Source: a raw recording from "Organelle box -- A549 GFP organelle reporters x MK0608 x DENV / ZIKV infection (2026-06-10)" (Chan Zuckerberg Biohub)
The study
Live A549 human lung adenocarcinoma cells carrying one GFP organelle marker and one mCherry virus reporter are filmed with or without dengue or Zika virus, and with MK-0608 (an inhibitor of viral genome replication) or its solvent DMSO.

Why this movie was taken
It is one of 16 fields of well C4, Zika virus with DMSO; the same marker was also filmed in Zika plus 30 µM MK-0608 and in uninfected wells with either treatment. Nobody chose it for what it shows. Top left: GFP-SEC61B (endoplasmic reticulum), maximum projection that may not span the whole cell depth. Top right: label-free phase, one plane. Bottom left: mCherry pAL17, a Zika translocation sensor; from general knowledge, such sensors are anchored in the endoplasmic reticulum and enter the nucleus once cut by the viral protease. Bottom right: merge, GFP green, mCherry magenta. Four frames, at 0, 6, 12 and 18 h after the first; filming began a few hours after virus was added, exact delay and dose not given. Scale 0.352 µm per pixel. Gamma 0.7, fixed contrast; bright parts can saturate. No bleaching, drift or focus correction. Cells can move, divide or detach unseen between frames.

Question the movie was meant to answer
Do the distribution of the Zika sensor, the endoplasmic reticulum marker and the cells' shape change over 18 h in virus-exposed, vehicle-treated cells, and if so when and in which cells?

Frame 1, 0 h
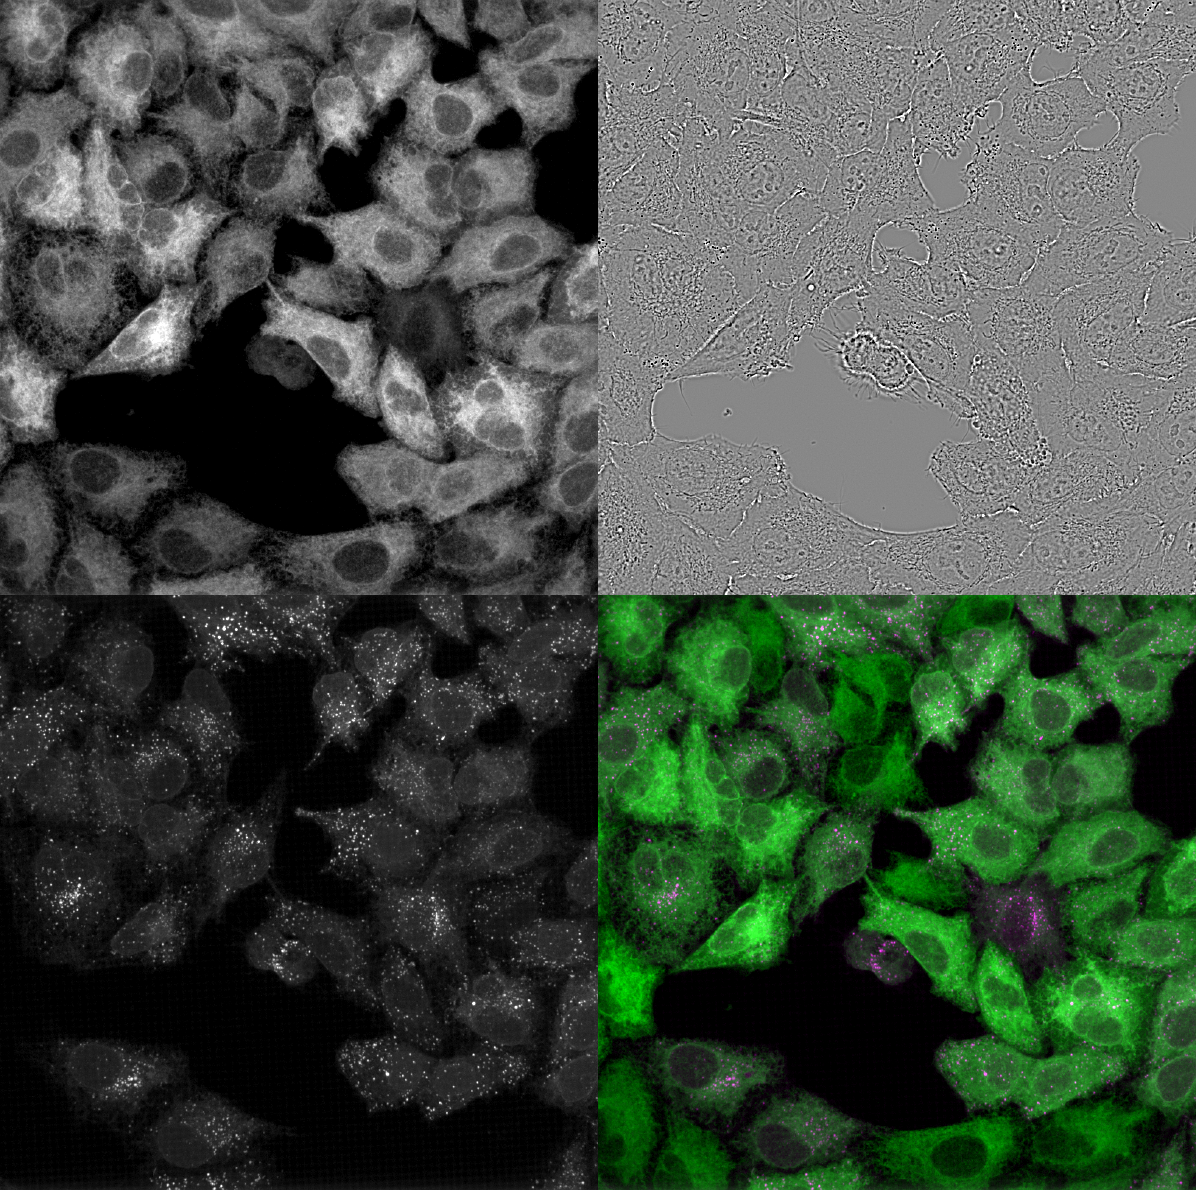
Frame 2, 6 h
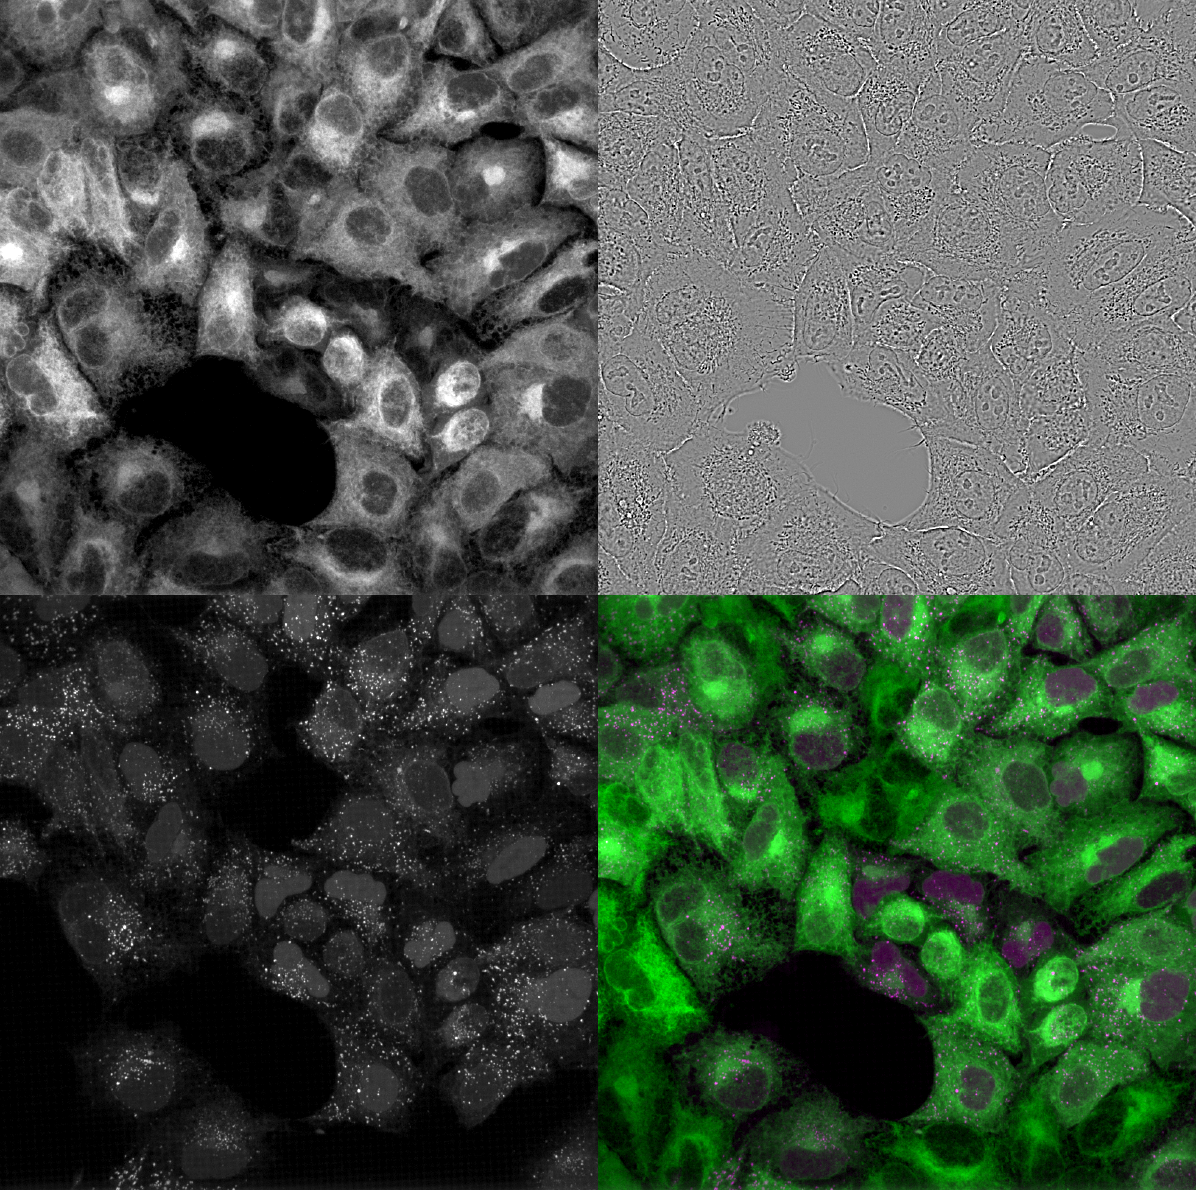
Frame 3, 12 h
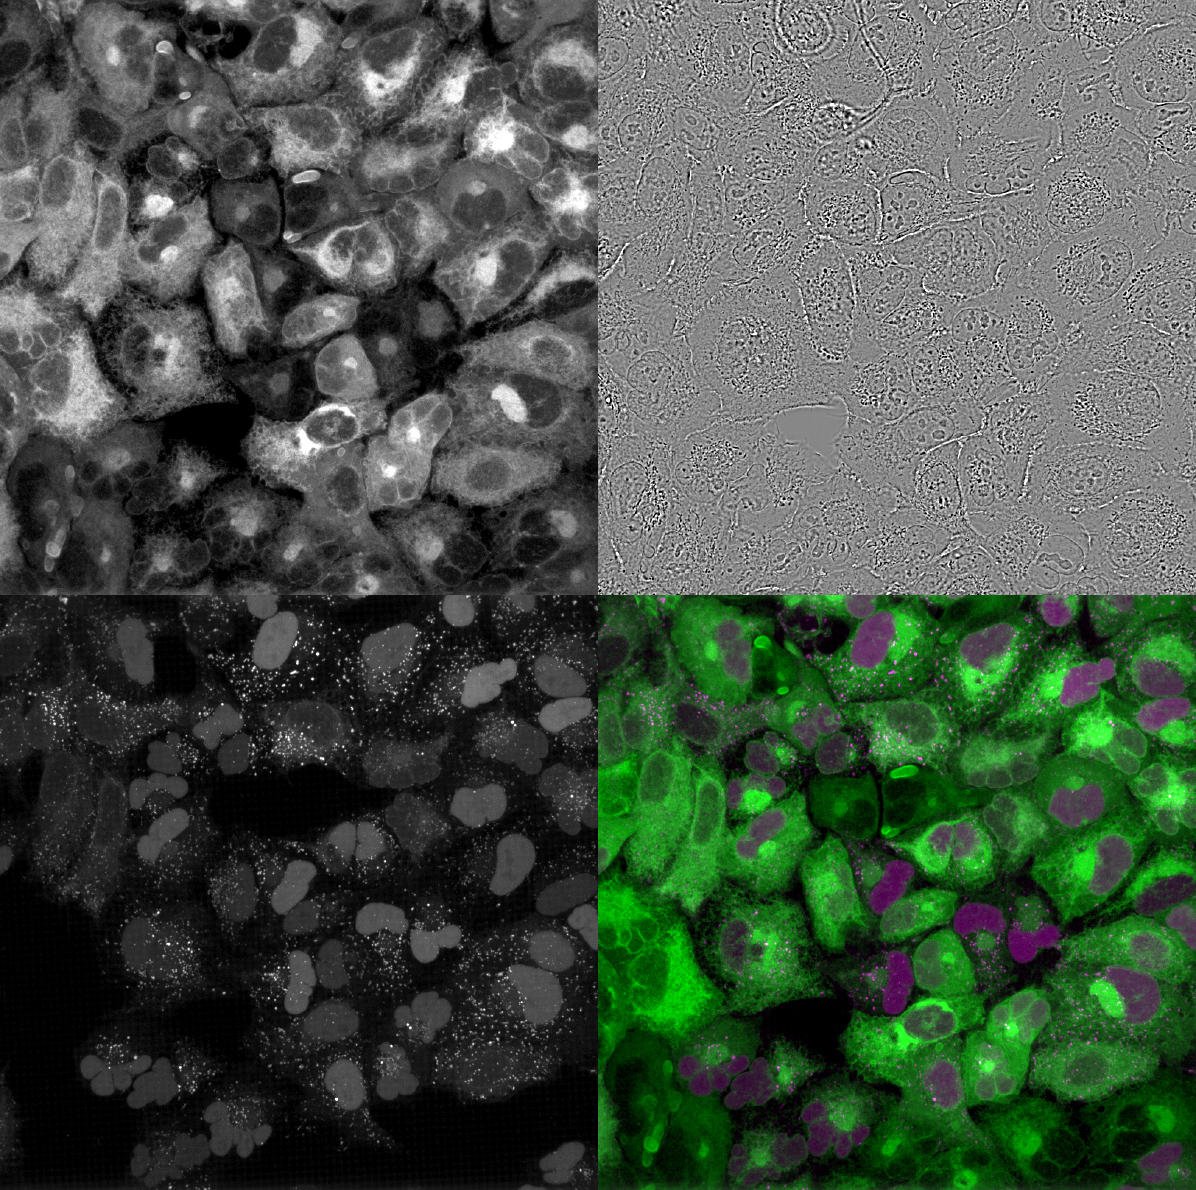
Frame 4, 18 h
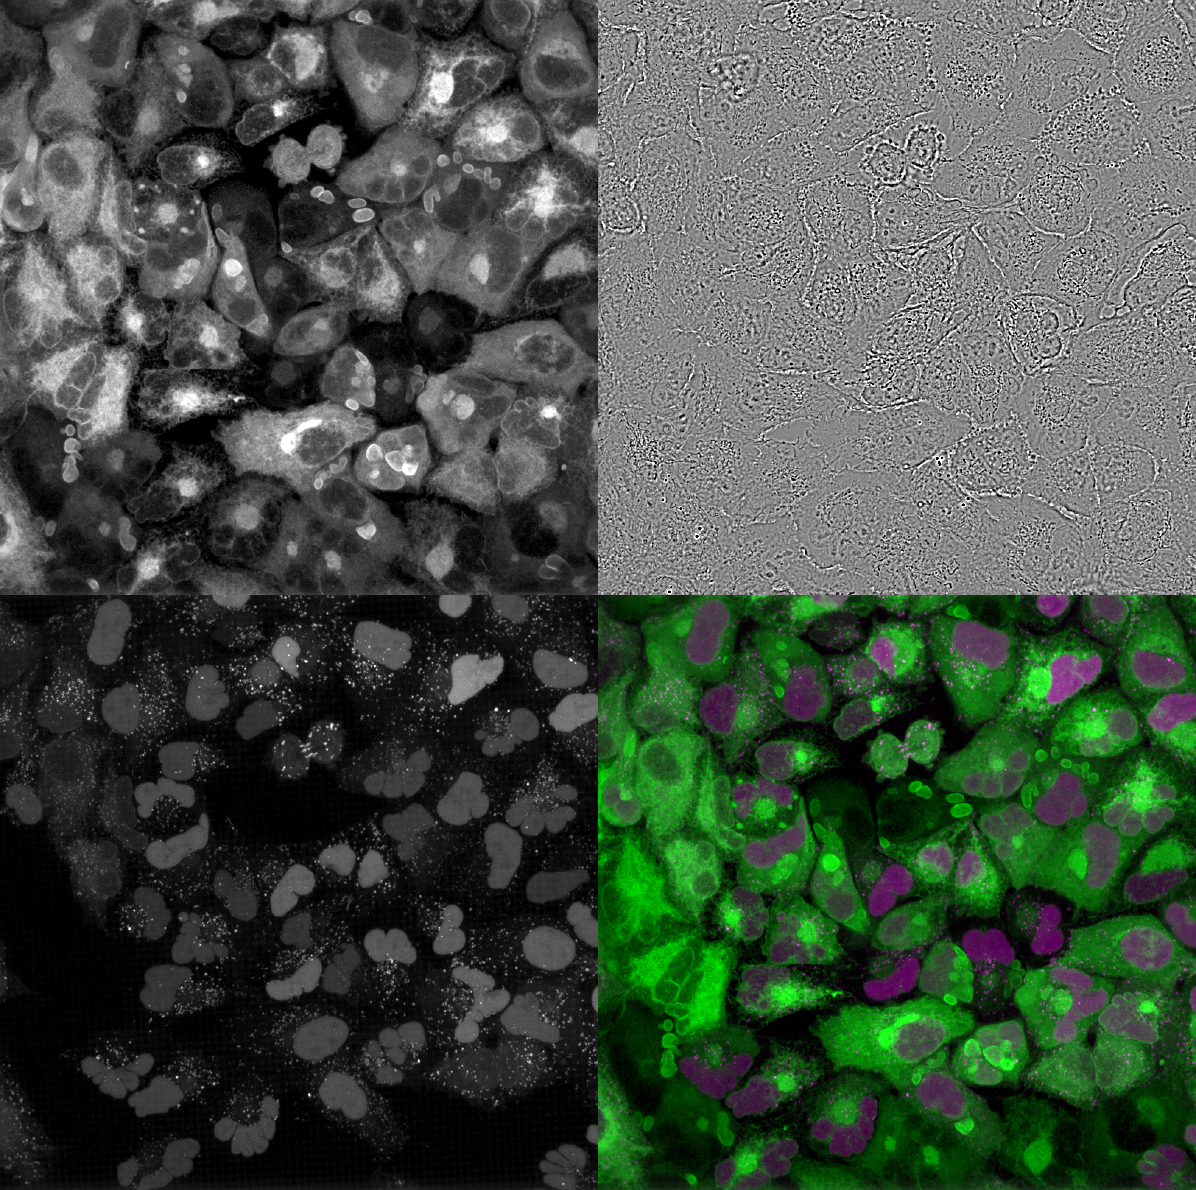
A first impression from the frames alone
Smooth oval or rod-shaped bodies with a SEC61B rim appear late, early examples lying in sensor-poor cells. The frames show micrometre-scale oval or elongated bodies with bright, smooth SEC61B outlines. They are scarcely seen at 6 h, a few are present at 12 h, and more at 18 h, some chained and others packed inside one cell. They have no obvious mCherry, and they differ from the compact juxtanuclear masses in outline and position. Stacked ER driven by reporter overexpression is known elsewhere, but the notes say the uninfected fields examined lacked these bodies. The stiff, smooth shapes and dimmer interiors also allow a guess the notes do not make: distended ER wrapped around a dense or crystalline luminal cargo, which could be viral or host protein. Such bodies would be a second ER response, separate from the masses.

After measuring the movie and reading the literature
Late smooth ER-rimmed bodies in Zika-exposed cells
In three Zika-exposed fields from one well, smooth oval or rod-shaped bodies edged by an endoplasmic-reticulum marker became common by 18 hours of filming and were not found in two uninfected fields; what they contain and how they form is untested.

The bodies are real, but their nature is untested: no z-stack, electron microscopy or stain exists here, all infected fields come from one well, and counts by eye were unblinded.

In Zika-exposed A549 cells, smooth ovals, rods and chains edged by GFP-SEC61B are scarce at 6 h, few at 12 h and common at 18 h. A fixed detector of compact sharp-edged objects gave 32, 44 and 20 at 18 h in three of three infected fields and none in two of two uninfected fields; objects with a brighter rim numbered 10, 6 and 6 against none. The detector also takes in juxtanuclear masses. About 17 of 54 main candidates were bodies by eye, and none of 31 control candidates. It missed faint rimmed bodies in one MK-0608-treated cell whose sensor had just entered the nucleus, and one uninfected field has ring-like features of another look, so absence is not absolute.

The first reader's placing is right for this movie: the early bodies cropped lie in sensor-floor cells, and 12 of 19 measured seeds at 18 h do too. Such cells cannot report infection. It is not general, since bodies also occur in cells with nuclear sensor in all three fields. Lack of mCherry holds in 19 of 19 main seeds outside the packed cell and 11 of 12 in C4_5, but 9 of 11 in C4_10 carry extra mCherry, probably from overlapping nuclear lobes. The packed cell mixes ER bodies with nuclear lobes.

Rims are about 2.8 times the median nuclear-envelope rim of the same cells, but only about 1.5 times its 90th percentile, with one body below it and some masks merged. Stacked membrane is possible, not shown. Phase is smoother inside in most main and C4_5 seeds, not in C4_10. Maximum projection did not create the bodies, because controls were projected alike, but it blurs hollow with filled and inside with on top.

Overexpression alone is unlikely: uninfected pixels cover the same GFP range. The crystalline-cargo guess has no direct support. In three selected cells a mass at 12 h gave way to bodies at 18 h; without tracking or a denominator, separateness from the masses stays open.

The best reading is late swelling or partitioning of ER in infected cultures, close to the Zika ER vacuoles reviewed in PMC6971992, with whorl-like walls (PMC8026990) as an alternative. What remains new is the rod-and-chain form and its live timing.

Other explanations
1. GFP-SEC61B overexpression alone (OSER), about 0.07: against, 0 of 2 uninfected fields have bodies although 59-60% of their pixels lie in the 0.05-0.30 GFP band and their medians are higher (0.23-0.24 v 0.13-0.16). This is pixel matching, not cell matching. PMC8026990 reports that SEC61B overexpression does not increase whorls.
2. Infection-triggered ER whorls, about 0.2: bright rims; against, large dim interiors and rods, and the rim excess over nuclear envelope shrinks to about 1.5 times with a like-for-like percentile.
3. Cargo-filled or crystalline ER (first reader's guess), about 0.12: smooth rods; against, bent forms (main 430,200), smooth phase contents; no cargo or stiffness test exists.
4. ER-coated nuclear lobes or fragments: by eye true for some in the packed cell and in C4_5 and C4_10; 9 of 11 printed C4_10 seeds carry extra mCherry. Does not fit main seeds outside the packed cell (0 of 19 with excess), although for sensor-floor cells mCherry cannot show a nucleus, so 12 of those 19 are uninformative on this point.
5. Surface blebs, debris or border structures, about 0.12: several lie at cell edges; against, others encircle nuclei (C4_5 at 289,290 and 245,93). Not decidable in projection.
6. Products of the compact juxtanuclear mass: in three cells chosen by eye (main 395,460; C4_10 360,260 and 285,148) a 12 h mass is reduced or gone at 18 h with bodies present. Identity over the 6 h gap rests on position only and there is no denominator; other cells keep both. Neither 'separate response' nor conversion is shown.

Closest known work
Nearest: PMC6971992 (opened), review: ER-derived cytoplasmic vacuoles and paraptosis-like death in Zika infection (citing Monel 2017, EMBO J, which I did not find or read), dilated ER lumen, virus arrays in dilated ER. Same: ER-derived compartments in infected cells. Left as new: SEC61B-rimmed rods and chains in live cells, with a 6 h time course and uninfected comparison.
PMC9555206 (opened): membrane-delimited vacuoles by EM in Zika-infected neural progenitors; cites HeLa, fibroblasts, astrocytes.
PMC8026990 (opened): drug-induced, PERK-dependent, SEC61-containing whorls labelled by GFP-SEC61B; no flavivirus.
PMC10754076 (opened): live ER clusters converge into perinuclear compartments in Zika-infected HeLa; matches the masses.
PMC7708840 (opened): SEC61B-GFP STED in Zika-infected U87; dense central crescent ER.
PMC13517270 (opened): one toroidal or spherical juxtanuclear replication compartment.
PMC9640912 (opened): dengue sensor with ER reporter; perinuclear ER rise.
PMC11157723 (opened): NS1 aggregates ER.
PMC4649990 (abstract only): Russell bodies, condensed cargo in dilated cisternae.
Only passages were read, so absence from these papers is not established.

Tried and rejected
A loose edge-only detector gave 45/48/23 in infected v 1/2/1 in the other three fields at 18 h but also caught masses and clutter and gave up to 12 hits at 0 h; a contrast, size and rim test was added. Rim/core and phase texture could not decide hollow from filled. The nuclear-envelope comparison was weakened on recheck by merged masks and by its unequal percentiles. My earlier claim that most hosts have nuclear sensor was withdrawn: those hosts were selected for segmentable nuclei, and 12 of 19 main seeds sit in sensor-floor surroundings. No calls were left for further tests. Not opened: D4_15, 0_12_002000, 0_5_002002, C4_4.

